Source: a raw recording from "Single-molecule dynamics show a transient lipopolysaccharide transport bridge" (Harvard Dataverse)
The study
The authors image single dye-labelled subunits (LptA, B, C, D or E) of the machine that carries lipopolysaccharide (LPS) from the inner to the outer membrane of bacteria, inferred to be live Escherichia coli. They record subunit movement and spot lifetimes, with several inductions or inhibitor treatments and controls.

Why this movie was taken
It is one of several recordings of labelled LptC, the inner-membrane-anchored subunit, in cells carrying arabinose-inducible extra wild-type LptC. Here arabinose was added (concentration unknown); uninduced movies are the controls. Yellow to white is labelled LptC (dye unknown) in TIRF, which lights only the cell side next to the coverslip. Blue is one inverted phase-contrast still from about 23 s earlier, repeated in every frame: it cannot show change and may be offset. 150 frames, 0.10 s apart, are the first 15.2 s of a 51 s recording; no stimulus is recorded during it. The crop is 30.7 µm wide (0.080 µm per pixel), chosen as spot-rich, smoothed and background-subtracted, with fixed contrast and no bleach or drift correction. Spots can vanish by bleaching, blinking or leaving the lit zone; some may be dye on the glass.

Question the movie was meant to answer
How do single labelled LptC molecules move when extra LptC is produced, compared with uninduced cells?

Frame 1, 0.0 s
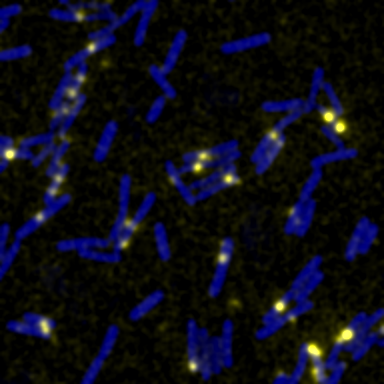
These rod-shaped cells, probably E. coli, build LPS at the inner membrane and must move it across the periplasm to the outer membrane. From other work, the LptB2FG ATPase extracts LPS and pushes it along a bridge of LptC, LptA and LptD; LptE supports LptD in the outer membrane. LptC is anchored by one transmembrane helix that packs against LptF and LptG. A labelled LptC built into a complete bridge should be tethered to both membranes and barely move, whereas one outside a bridge should diffuse in the inner membrane. Arabinose-induced wild-type LptC could compete for bridge sites, so I would expect more labelled molecules to be free, but this remains to be tested.

At this moment labelled LptC is sparse: many cells show no spot and others only one or a few, as in the isolated rod with a spot toward one end. Some spots are compact, while others are dim or smeared, which could reflect movement during exposure, neighbouring molecules or defocus. The brightest, including a pair between touching cells, may contain several dyes or be dye on the glass. One frame cannot separate bound from mobile LptC; displacement and persistence over the next frames will.

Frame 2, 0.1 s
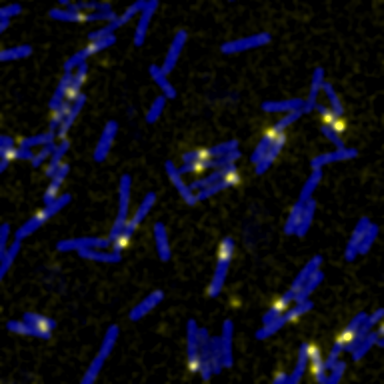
Labelled LptC already seems to show two behaviours, though one 0.1 s step only hints at them. A single-helix protein free in the inner membrane would be expected to wander roughly 0.2-0.3 µm in this time, whereas a bridge-bound one should stay almost in place. The two neighbouring molecules in the central cell cluster hold position and stay compact, as tethered LptC would, although dye stuck to the glass would look the same. In the isolated rod, the main signal lies about a quarter of a micrometre closer to the near pole and stretches into two lobes, fitting diffusion or a second labelled molecule brightening beside it. A faint spot also appears at the opposite pole.

Among the cells meeting in a V, two diffuse signals give way to one compact spot, while a few dim spots elsewhere fade. Movement, blinking, bleaching or leaving the lit zone could each explain these losses. Repeated steps are needed to separate bound from free LptC, and uninduced cells to test the arabinose effect.

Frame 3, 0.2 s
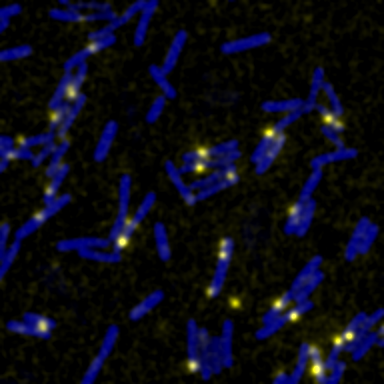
LptC in the isolated rod now looks like at least three labelled molecules or groups. The two-lobed signal has resolved into two spots about 0.9 µm apart, with a third brightening at the far pole. This favours the second-molecule reading of the earlier lobes over one molecule smearing as it diffused, and the main spot barely moved in this step, so it may be slow or only briefly confined.

The neighbouring pair in the central cluster stays within roughly 0.1 µm for a third frame, still consistent with bridge-tethered LptC or stuck dye. Elsewhere, a compact spot appears at the side of a clustered cell where almost none was visible, while one of the bright pair between touching cells dims sharply. Either could be a molecule changing speed, blinking or shifting in the lit zone. A spot well outside any cell also brightens, probably dye on the glass, so brightening alone does not show LptC binding.

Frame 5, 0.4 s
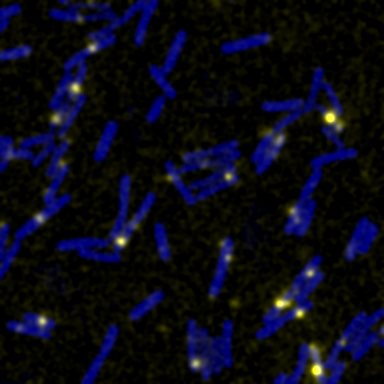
The labelled LptC pool now shows both mobility and rapid turnover of signal. In the paired-rod cluster near the isolated rod, one molecule stays compact while travelling about 0.5 µm along its cell over 0.2 s, as LptC free in the inner membrane could. A spot in the neighbouring cell moves less than 0.2 µm, so it may be held in a bridge. The isolated rod's main spot is not simply confined, as I suggested: it shifts about 0.5 µm, mostly across the cell, and dims.

The central pair fails one molecule after the other, the upper nearly gone by 0.3 s and the lower by 0.4 s, with no clear track leading away. Bleaching or blinking is likeliest, though release followed by fast, blurred diffusion is possible. The spot outside the cells also fades, showing that loss alone does not report bridge disassembly. Farther up the paired rods, a faint signal sharpens into a compact spot, perhaps LptC slowing or entering the lit zone.

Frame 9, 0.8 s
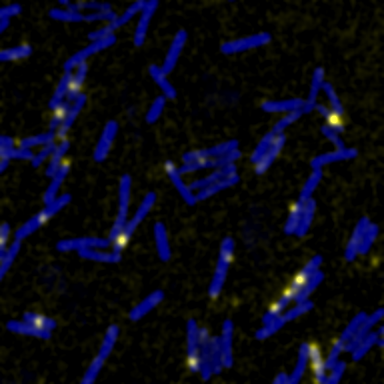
LptC in the paired-rod cluster now shows slow and mobile behaviour along one cell. The upper molecule steps toward the middle in successive frames, covering roughly 1 µm in 0.4 s, the range expected for LptC diffusing freely in the inner membrane, though it dims and then sharply brightens, so a second molecule may have taken over or overlapped. The bright signal lower down, my bridge candidate, resolves into two spots at 0.5 s; the nearer to mid-cell then stays within about 0.2 µm, as a bridge-bound LptC would, while the other drifts about 0.4 µm toward the end.

The molecule that had been travelling along the neighbouring rod covers about another 0.4 µm and fades by 0.7 s. A central-cluster molecule that barely moved disappears between 0.7 and 0.8 s, and the bright spot in the curved cell beside the bottom cluster collapses between 0.5 and 0.6 s, leaving diffuse signal that already ran along that cell. Abrupt losses without a clear departing track favour bleaching or blinking, although in the curved cell release into a mobile pool could look the same, so these lifetimes may measure the dye rather than bridge stability. The spot where cells meet in a V stays put and bright, tethered LptC or stuck dye.

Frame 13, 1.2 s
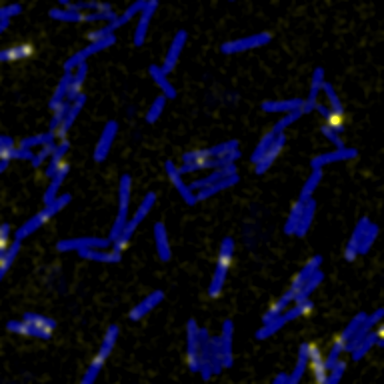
LptC in the paired-rod cluster now behaves mostly as if held. The upper spot, which I had followed toward mid-cell, stays within about 0.25 µm from 0.8 to 1.1 s. That could be a diffusing molecule captured into a bridge, but its sharp brightening at the stop equally fits a second, already tethered molecule taking over. The lower spot is steadier still, within about 0.15 µm. The middle one holds until 1.0 s, then gives way to a dimmer spot about 0.8 µm along the cell, either release and rapid diffusion or a different molecule.

By 1.2 s the upper and lower spots have collapsed nearly in place, which favours bleaching or blinking over bridge disassembly. The V-junction spot also fades after 1.0 s, while the brightest spot, in the upper cell chain, persists almost unmoved, as a multi-dye spot or stuck dye might. The isolated rod's LptC creeps about 0.4 µm and brightens, and fresh signals in other cells replenish the visible pool.

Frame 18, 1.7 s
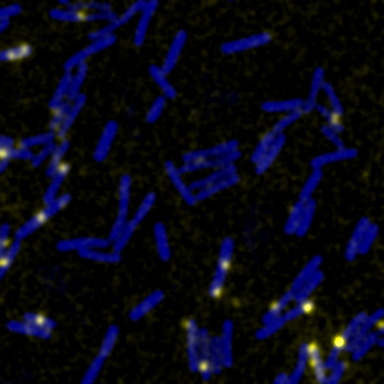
LptC visible over this half second is mostly held or slow, though the best candidate is not fixed. In the paired-rod cluster, the molecule at the lower rod's pole moves about 0.4 µm out to the rod's end and partly back while dimming and re-brightening. That is more than a firm tether predicts, so loosely confined LptC or overlapping dyes of changing brightness fit better. Near the opposite end of the cluster, a spot appears at 1.3 s and is gone by 1.5 s with no track away, so it gives no clear binding time.

In the isolated rod, the far-pole signal strengthens as the main one weakens. They are about 2.5 µm apart and coexist throughout, so this is not one molecule crossing the cell.

The brightest spot in the upper chain drops over 1.6-1.7 s without moving, supporting several dyes bleaching or blinking. Another at a cluster edge brightens in place from 1.5 s, yet a spot outside cells flashes for one frame, so brightening does not prove LptC capture. Fast LptC may be blurred below detection, biasing us toward bound molecules.

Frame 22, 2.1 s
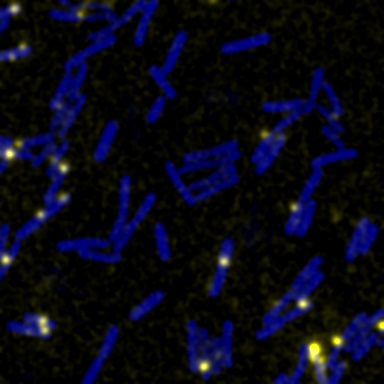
LptC remains mostly slow or held, but one candidate keeps moving. The molecule at the lower rod's pole in the paired-rod cluster, which had already strayed about 0.4 µm, shifts roughly 0.45 µm inward by 2.1 s, mostly in the first step, while brightening and then dimming. That is slow for free LptC, and could be loosely confined motion or overlapping dyes changing brightness. Its partner across the gap fades almost in place by 2.0 s. At the upper end of the curved cell beside the bottom cluster, LptC signal brightens abruptly from 1.8 s and shows several overlapping spots by 2.0 s, freshly lit or arriving molecules.

In the isolated rod, both LptC signals dim by 1.9 s and recover at 2.0 s near the same sites; the far-pole one then disappears within one frame with no track leading away. This favours dye blinking or bleaching over unbinding, as does a spot at a lower cell cluster that dims at 1.8 s and returns in place.

In the small two-rod cluster above the paired rods, a faint signal sharpens by 1.9 s and moves only about 0.2 µm before dimming. LptC capture is possible, but dye recovery or entry into the lit zone would look the same.

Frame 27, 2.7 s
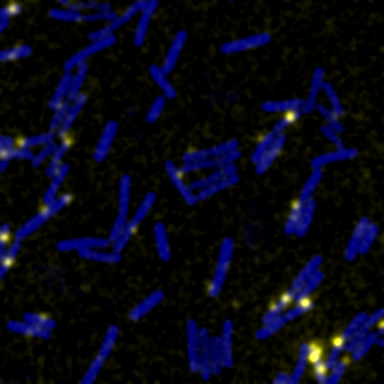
Labelled LptC again looks mostly held or confined, and much of the turnover is probably dye behaviour. In the paired-rod cluster, the molecule near the lower rod's pole now stays within about 0.3 µm while dimming at 2.2-2.3 s and then recovering. This fits a loosely held molecule with a blinking dye, though overlapping dyes remain possible. Across the gap, two LptC spots about 1.1 µm apart sharpen from 2.4 s and move little, as captured molecules or recovering dyes would. In the curved cell, bright spots still crowd the upper end, and another lights up nearer its middle by 2.4 s.

In the small two-rod cluster, LptC seems to jump 0.9 µm in one step, but both sites are lit by 2.4 s, so two alternating molecules explain it better than diffusion.

Losses happen in place: the comb-shaped cluster's bright spot vanishes between 2.2 and 2.3 s, and the isolated rod's main signal fades by 2.4 s. A spot outside any cell lasts only about 0.3-0.4 s too, so lifetimes this short cannot be assigned to bridge disassembly.

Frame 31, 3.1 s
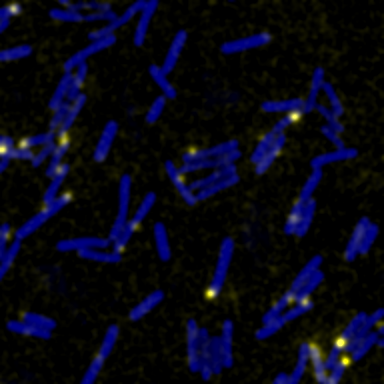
LptC now shows a mobile pool more clearly, alongside molecules that look held. In the curved, spot-rich cell beside the bottom cluster, which has carried diffuse signal along its length since the start, the spot nearer mid-cell gives way to a streak at 2.8 s, the spots at the upper end stay compact until 3.0 s, and mostly a smear is left by 3.1 s. Free LptC moving during the exposure would look like this, though several blinking molecules could too. Next to it, a neighbouring spot brightens in place and stays, as captured LptC or recovering dye would.

At the isolated rod's pole, LptC shifts about 0.35 µm as it brightens, then stays within roughly 0.15 µm. Capture is possible, but the curved pole also confines movement.

Of the two paired-rod spots across the gap, one vanishes in a single step; the other wanders about 0.4 µm, so it is less firmly held than I suggested. The molecule opposite stays within about 0.2 µm while flickering. A one-frame flash outside any cell again shows that brief appearances need not be LptC binding.

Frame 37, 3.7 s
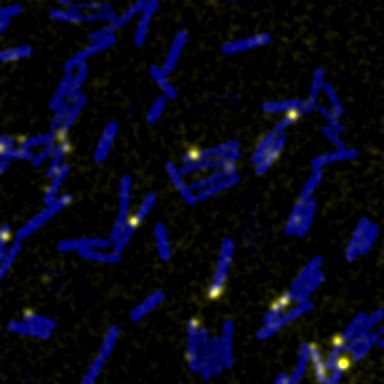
LptC over this interval looks mostly slow or held, with a few molecules that clearly travel. In the slanted cell of the central cluster, a molecule holds until 3.3 s, then moves about 0.7 µm toward the lower pole within 0.3 s while fading, and is gone by 3.7 s. Steps near 0.25 µm per frame are in the range expected for free LptC, so release from a bridge would look like this, but so would a loosely confined molecule that bleaches. Its neighbour at the cluster corner wanders only about 0.3 µm.

In the paired rods, the flickering molecule I called held disappears between 3.2 and 3.3 s. In the upper rod, two LptC spots then close from about 1.3 to 0.7 µm apart, slower than expected for free LptC, as transient or crowded interactions might cause.

LptC at the isolated rod's pole creeps about 0.4 µm and stretches inward by 3.7 s, weakening the capture reading. A faint molecule in the V sharpens almost in place at 3.6 s, either slowing or dye recovery. The curved cell's signal remains smeared, consistent with its mobile pool.

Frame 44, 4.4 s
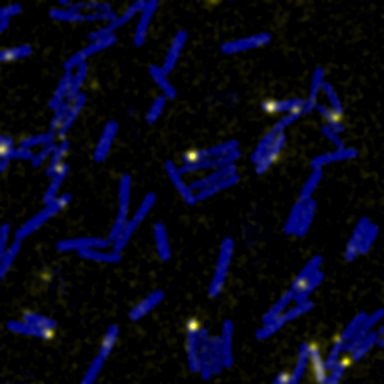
LptC in the upper of the paired rods now separates into a held and a more mobile molecule. The lower spot stays within about 0.1 µm from 3.8 to 4.3 s, as bridge-tethered LptC would, then vanishes in one step, more like bleaching or blinking than release. The upper one moves away to about 1.15 µm by 3.9 s, then leaves only a faint streak. The earlier approach therefore probably needs no interaction or crowding. LptC that appears about 2 µm farther along is probably a different molecule.

In the isolated rod, the polar LptC signal splits into two lobes and shifts about 0.6-0.7 µm inward by 4.1 s before fading, so stable polar capture is unlikely; one mobile molecule or two overlapping ones fit.

At the comb cluster's corner and a rod pole in the upper-right chain, LptC brightens almost in place, through capture or dye recovery. A one-frame flash outside cells keeps both possible.

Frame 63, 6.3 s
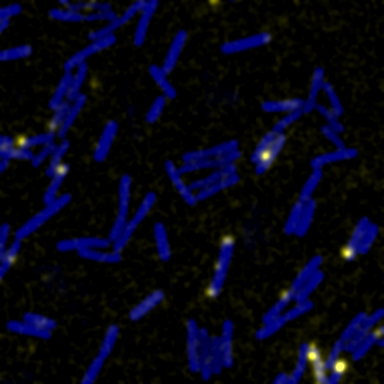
LptC now includes molecules that look held or confined for about a second or more. At the rod pole in the upper-right chain it stays within about 0.4 µm until 5.7 s, then is gone by 6.0 s. At the comb cluster's corner it dims nearly in place and is lost by 5.7 s. In the side-by-side cells, LptC signal stays in view from 4.4 to 6.3 s: it wanders about 0.8 µm by 5.5 s, dims, then brightens within about 0.3 µm, so loose confinement or a replacement is possible. These outlast the brief flashes outside cells, which fits bridge-tethered LptC better than before, though stuck or multi-dye spots and polar confinement remain possible.

In the isolated rod, mid-cell LptC at 4.7 s becomes two spots about 0.8 µm apart, both gone by 5.3 s. LptC then appears at one pole and, by 6.3 s, at the other too, over 4 µm away. Several molecules must be involved, and diffusion cannot be linked across these gaps.

In the paired rods, LptC shifts about 0.6 µm, then stays nearly still until 5.0 s before disappearing, perhaps captured briefly or bleached. The curved cell remains smeared, as expected for a mobile pool.

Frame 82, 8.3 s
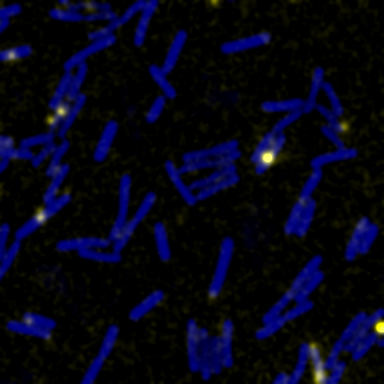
LptC that looks confined now persists longer at one site. In the paired-rod cluster, a spot stays within about 0.5 µm from 6.3 to 8.0 s, while free LptC would probably have wandered a micrometre or more along the rod. Other spots flicker on 0.5-0.8 µm away at 6.8 s and around 7.3 s, so more than one molecule contributes, and the first is gone by 8.3 s. Loose bridge tethering fits, though successive or overlapping molecules remain possible. A new spot in the long slanted rod at the left also holds, from 7.4 s onward.

Persistence can mislead. In the side-by-side cells at the lower end of the upper-right chain, LptC looks unmoved between 6.3 and 8.3 s, yet its spot gives way to diffuse signal by 6.9 s before a compact one returns. This could be blinking, or mobile LptC replaced by another molecule that slows there. Beside the curved cell, a bright spot dims at 6.9 s, recovers within about 0.3 µm by 7.3 s and is gone by 7.7 s, more like dye fluctuation than unbinding and rebinding. The curved cell itself stays smeared.

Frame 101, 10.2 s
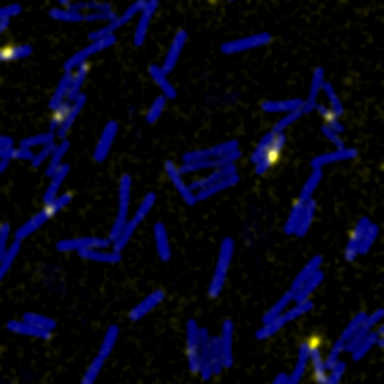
LptC gives its most persistent signal of this interval in the side-by-side cells of the upper-right chain. A bright spot there stays visible from 8.3 to 10.2 s while wandering only about 0.6 µm, less than free LptC probably would, so loose confinement or a tether that itself drifts fits. In the side-by-side rods at the tip of the long right-hand chain, LptC sharpens by 8.6 s, stays within about 0.4 µm for a second, creeps slightly by 9.9 s and is faint by 10.2 s, so tethering is plausible there too. In the small cluster nearby, LptC appears by 8.9 s, is missing at 9.9 s and weakly returns at the same place, more like blinking than unbinding and rebinding.

My hold in the long slanted rod at the left now looks weaker: its LptC signal splits and shifts, is nearly absent at 9.9 s, then reappears about 0.9 µm from its 8.3 s position, through diffusion or a second molecule. The curved cell's smear becomes partly compact at its upper end, brightening by 10.2 s as mobile LptC might on slowing there, or as another dye recovers. A spot outside the cells flickers in place too, so persistence alone cannot prove tethering.

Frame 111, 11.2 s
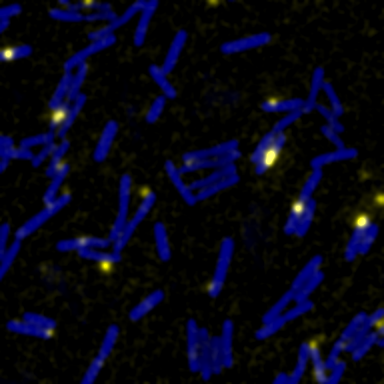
Labelled LptC gives its tightest hold in the side-by-side cells of the upper-right chain. The bright spot there stays within about 0.2 µm until 11.0 s, stepping only about 0.06 µm per frame, as bridge-tethered LptC would; a second spot then brightens beside it, stretching the signal. At the tip of the long right-hand chain, LptC is missing at 10.5 s, returns within roughly 0.3 µm by 10.7 s and is bright from 11.0 s. One tethered molecule with a blinking dye fits, though a replacement at the same site would look alike. In the small cluster nearby, diffuse LptC signal near one cell end gives way by 10.9 s to a compact spot about 2.5 µm away, too far for probable free diffusion in 0.2 s, so probably a different molecule. It then creeps about 0.45 µm while brightening, which argues against a firm tether.

The spot at the curved cell's upper end hardly moved before dimming from 10.7 s, so dye loss explains it better than release; the smear below persists. LptC in the long slanted rod similarly holds until 10.7 s, then fades in place. New spots outside the cell outlines, some perhaps explained by overlay offset, again show that sudden brightening need not mean bridge assembly.

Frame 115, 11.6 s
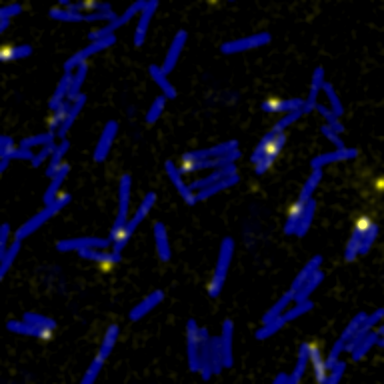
LptC in the side-by-side cells of the upper-right chain now shows two molecules behaving differently. The stretched signal separates into two spots: the lower fades almost in place and is lost by 11.5 s, as bleaching or blinking would produce, while the upper creeps about 0.5 µm along the cell by 11.6 s. That creep is slow for free LptC but more than a firm tether predicts, so it may be loosely confined.

At the tip of the long right-hand chain, LptC stays within about 0.15 µm until 11.5 s, then dims and shifts about 0.2 µm. In the small cluster nearby it remains bright within roughly 0.4 µm, confined rather than fixed.

LptC sharpens where the V's arms meet from 11.4 s, and at a rod end in the central cluster; neither moves much, so capture and dye recovery remain equally plausible. Outside the cells, one spot is replaced by another 1.2 µm away while a second holds to within about 0.1 µm, as stuck dye would, so neither jumps nor holds alone report LptC binding.

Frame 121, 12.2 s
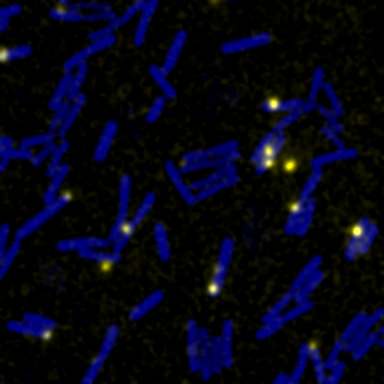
LptC in the small right-hand cluster now weakens my reading of it as firmly held: the molecule stays near its site until 11.8 s, then moves stepwise about 0.7 µm into the cluster by 12.2 s while remaining visible. That is within reach of free diffusion, so release from a bridge is possible, as is a molecule that was only loosely confined.

At the tip of the long right-hand chain, LptC is missing at 11.8 s and returns within roughly 0.2 µm, again favouring a held molecule with a blinking dye. LptC near a rod end in the upper-right chain, within about 0.25 µm throughout, is a steadier candidate.

In the side-by-side cells, a second LptC spot brightens nearly in place from 11.8 s, about 1 µm from the persisting one, through capture or dye recovery. In the isolated rod, two LptC spots coexist before the polar one dominates, so one molecule arriving at the pole cannot explain everything. The central cluster's LptC disappears in place, probably through dye loss.

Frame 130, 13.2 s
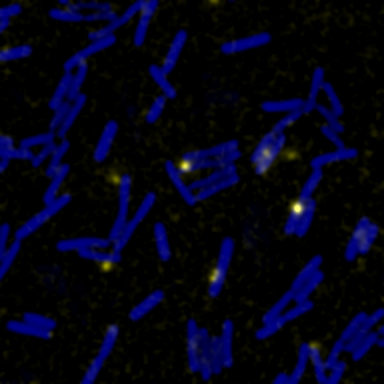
LptC gives its longest-lived hold candidate at the tip of the long right-hand chain: it stays visible and within about 0.45 µm throughout. Free LptC would probably have wandered farther, so a bridge is plausible, but the molecule shifts about 0.1 µm per frame while an off-cell spot below the V keeps within 0.1 µm altogether. That makes stuck dye a poor explanation and points to loose confinement rather than a rigid tether. The rod-end molecule I called steadier is less convincing. It dims at 12.4 s, recovers while creeping about 0.4 µm, then is gone by 13.1 s.

In the small right-hand cluster, the compact LptC spot weakens at 12.6 s and only diffuse signal remains by 12.9 s. Release into a mobile pool would look like this, but some diffuse signal was already there, so the spot may simply have bleached. The side-by-side cells likewise end mostly diffuse.

In the isolated rod, polar LptC gives way to two spots about 1 µm apart, then one lying inward, so polar capture again looks unlikely. LptC at the central cluster's edge brightens nearly in place by 13.1 s, through capture or dye recovery.

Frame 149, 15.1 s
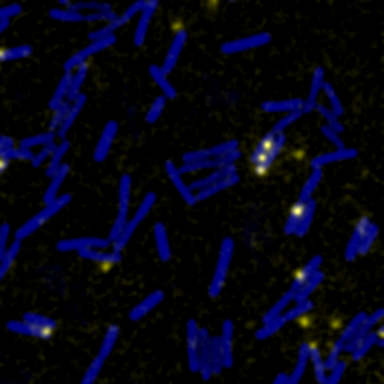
LptC at the tip of the long right-hand chain remains the most persistent candidate, but not a plainly fixed one. The signal dims and lies about 0.5 µm farther into the cell at 13.5-13.8 s, then is bright again by 14.1 s within roughly 0.25 µm of its old site. A held molecule blinking over a diffuse neighbour fits, as does one loosely confined molecule; an off-cell spot below the V persists equally long but stays within about 0.1 µm, so dye stuck to the glass does not explain this wandering signal.

In the isolated rod, LptC moves about 0.5 µm toward the pole, lingers there, then fades and is gone by 15.1 s, so brief polar confinement is possible after all. The side-by-side cells' diffuse LptC pool gives way to three compact spots, so at least three molecules are visible, slowing or freshly lit. LptC also brightens nearly in place in the paired rods and the lower-left pair. Whether arabinose shifts this mixture needs uninduced cells.

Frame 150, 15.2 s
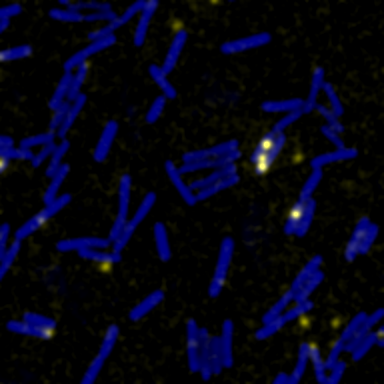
LptC shows held and mobile behaviour side by side in one place over this last 0.1 s. In the side-by-side cells, the upper and middle molecules each move less than about 0.1 µm, as tethered LptC would, while the lowest shifts roughly 0.3 µm inward and brightens, a step free LptC could make. All three stay visible, so this contrast is less ambiguous than an appearance or loss, although one step cannot establish binding.

LptC at the tip of the long right-hand chain shifts about 0.3 µm farther into the cell, again more like loose confinement than a rigid tether. In the small cluster nearby, diffuse LptC signal extends along the cell, fitting a mobile pool. The paired-rod molecule that had just brightened vanishes in one step, through dye loss or a fast move into blur, so its brightening gives no evidence of stable capture. Off-cell spots persist, and the arabinose effect still needs uninduced cells.

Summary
LptC is the inner-membrane-anchored part of the bridge that, from other work, carries LPS to the outer membrane. A bridge-bound LptC should be nearly immobile, and a free one should diffuse along the membrane. Over 15.2 s, labelled LptC looked like a mixture. A paired-rod molecule travelled about 0.5 µm in 0.2 s by 0.4 s, while another there stayed within about 0.1 µm from 3.8 to 4.3 s. LptC in the side-by-side cells stayed within about 0.2 µm from 10.2 to 11.0 s. LptC at the tip of the long right-hand chain kept returning near one site from 8.6 s, but wandered up to 0.5 µm or more. Compact spots typically moved about 0.1 µm per frame, three times the jitter of a spot outside the cells, so most were confined rather than rigidly fixed. The curved cell was smeared from the start, probably mobile or overlapping LptC, and faded strongly by about 12 s. Many signals appeared or vanished in place, so dye behaviour probably dominates many lifetimes. No LPS transport or bridge assembly was observed directly.

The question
The movie answers this partly. It shows that, with arabinose present, some labelled LptC stays nearly still, much of it moves slowly within a few tenths of a micrometre, and some takes steps that free LptC could make. The clearest evidence is the travel at 0.2-0.4 s, the 0.7 µm run at 3.3-3.6 s, the holds at 3.8-4.3 and 10.2-11.0 s and the stepwise 0.7 µm movement at 11.8-12.2 s. It cannot show whether extra LptC frees labelled molecules from bridges. Two uninduced recordings measured the same way gave a median step of about 0.10 µm per frame, against 0.11 µm here and 0.08-0.14 µm across four induced recordings, so no consistent shift is evident. Spot density differs greatly between recordings, fast molecules blur and are undercounted, bleaching shortens lifetimes, and neither induction level nor bound fraction was measured. Competition for bridge sites remains unresolved.

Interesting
LptC often crept or wandered 0.3-0.7 µm over several frames (8.3-10.2 s, 11.2-11.6 s), between a firm tether and free diffusion. It might be bound to LptB2FG without a complete bridge, or sit in a bridge whose outer-membrane partner also moves a little: in E. coli, the outer-membrane transporter FepA was confined to a radius of about 0.18 µm [PMC5147803], and a trans-envelope link slowed the inner-membrane protein TolA to outer-membrane-like mobility [PMC5852019]. Low confidence: overlapping dyes could explain it. Track it in cells depleted of LptA or LptD, or with LptC mutants that cannot bind LptFG.

LptC signal kept returning near one site at the tip of the long right-hand chain (8.6-15.2 s), suggesting a long-lived bridge with a blinking dye, or a site that successive molecules occupy. Its wandering argues against dye stuck to the glass. Moderate confidence in recurrence, low in cause. Compare with fixed cells, and use two dye colours on LptC to detect replacement.

The curved cell stayed smeared for about 12 s while many neighbours showed little signal. Arabinose induction can vary between cells, so its mobile LptC pool may be larger; uneven labelling or TIRF contact could do the same. Low confidence. Co-express a reporter with the extra LptC and compare mobility cell by cell.

